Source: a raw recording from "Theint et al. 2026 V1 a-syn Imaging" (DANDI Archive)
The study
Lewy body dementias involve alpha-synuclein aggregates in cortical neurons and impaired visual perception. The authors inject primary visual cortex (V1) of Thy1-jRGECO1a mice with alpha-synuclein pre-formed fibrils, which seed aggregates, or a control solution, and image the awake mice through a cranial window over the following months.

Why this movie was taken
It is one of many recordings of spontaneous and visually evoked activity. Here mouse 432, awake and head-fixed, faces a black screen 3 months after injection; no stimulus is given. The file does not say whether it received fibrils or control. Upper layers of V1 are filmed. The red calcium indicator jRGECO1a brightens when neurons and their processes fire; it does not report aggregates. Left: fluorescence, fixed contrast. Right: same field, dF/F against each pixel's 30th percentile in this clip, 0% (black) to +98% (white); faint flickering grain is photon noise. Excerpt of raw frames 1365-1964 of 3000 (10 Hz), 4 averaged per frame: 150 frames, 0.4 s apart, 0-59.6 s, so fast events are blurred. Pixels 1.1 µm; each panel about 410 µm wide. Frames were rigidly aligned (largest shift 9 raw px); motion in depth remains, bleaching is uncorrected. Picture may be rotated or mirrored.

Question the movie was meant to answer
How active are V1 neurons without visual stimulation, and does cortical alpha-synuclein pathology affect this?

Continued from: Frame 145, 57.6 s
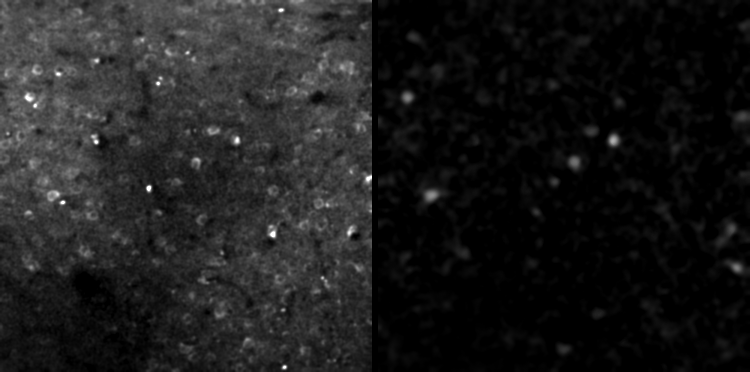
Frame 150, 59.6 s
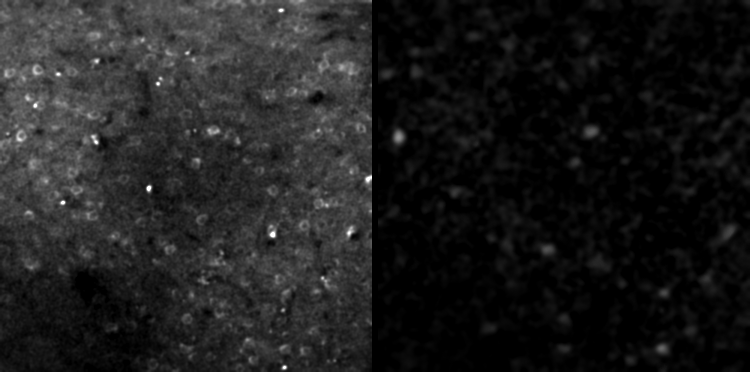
The network ends the clip as it spent most of it, with firing passing among a few neurons and no shared burst. The four somata that were clearly active at 57.6 s are weak or near baseline by 58.0 s, consistent with calcium clearance, although one also loses its outline, so a depth shift may add to that drop.

Others then take over. A neuron below the field's centre is modestly active at 58.0 s, weak at 58.4 s, strong at 58.8 s and fading afterward. Another at the field's edge is active at 58.4 and 58.8 s, weak at 59.2 s and bright again at 59.6 s. Both keep visible rings, so renewed spiking is likely.

The neuropil is faintly raised at 58.0 s, mostly at or below baseline at 59.2 s and faintly patchy again at 59.6 s, too weak to indicate shared drive. Whether this sparse, rotating activity is altered by alpha-synuclein cannot be judged from one mouse of unknown treatment.

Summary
Pyramidal neurons in upper V1 fire without visual input, probably driven by recurrent cortical input and internal state. Calcium enters with spiking and is then cleared: isolated bursts fall to about half within one 0.4 s frame and are nearly gone within a second. Through most of the minute, activity passed among small, changing groups, typically two to five somata clearly above their surroundings at a time. Some returned: one neuron near the centre burst at 20.0, 21.6 and 24.4 s, and another at 52.4 and 56.4 s.

Around 9.6, 24.4, 27.2 and 42.0 s, many somata and the neuropil (9-15%) rose together, then subsided within about a second, suggesting brief shared drive. Smaller neuropil rises of 7-8% came at 18.8, 46.8 and 51.6-53.2 s, so these episodes grade into the background. Lulls followed, notably near 11.6, 28.4-29.6 and 44.4 s.

The tissue shifted around 26.0-26.4, 32.0 and 36.0 s and moved most from 37.2 to 41.2 s, probably because the mouse moved. In that last stretch the neuropil stayed mostly raised and more somata looked active, but blurred rings show that depth had changed, so this cannot be read simply as more firing.

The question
The movie answers this partly. V1 stays active before a black screen, with sparse firing, single-cell bursts (12.0, 32.4 s) and brief shared episodes (27.2, 42.0 s). One other recording from this mouse and two from other mice look similar. True spike rates cannot be read from averaged dF/F, which also depends on baseline and depth; 26.0-26.4, 32.0 and 37.2-41.2 s are the least secure.

It does not answer whether alpha-synuclein pathology matters. Treatments are unknown here and in the comparison recordings, and there is no aggregate label. In somatosensory cortex, mice injected with fibrils in the striatum showed raised spontaneous activity after nine months (PMC8643497), but neither the sparse firing nor the bursts here can be called abnormal. That needs motion-corrected event rates from many fibril and control mice.

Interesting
1. Shared episodes are brief and recur irregularly. They could reflect fluctuating arousal or recurrent bursts of cortical input. I am moderately confident that some are neural, because rings were sharp at 27.2 and 42.0 s, but not of their cause. Movement is not a sure explanation: in darkness only about a quarter of layer 2/3 excitatory neurons responded to running (PMC5030095). Recording pupil, running and local field potential, with a calcium-independent reference fluorophore to control for motion, would test this.

2. A few neurons burst repeatedly, more unevenly than equal random firing would give, while close neighbours often diverge. Pairs within about 50 µm were only slightly more correlated than shuffled pairs, which local contamination could explain. The repeaters may be more excitable or share recurring input; a stable, special subset is not established by one minute. Longer tracking against shuffled event times, then targeted patch recordings, would test it. Staining aggregates afterward could show whether these cells carry them.

3. Somatic and neuropil activity are loosely coupled: outside the moving stretch, the number of active somata and the neuropil level correlate only moderately (about 0.4), and somata fired over quiet neuropil at 16.8 s. Input from outside the plane could explain this. My confidence is low to moderate because of depth motion. Multiplane imaging with separately labelled axons would test it.

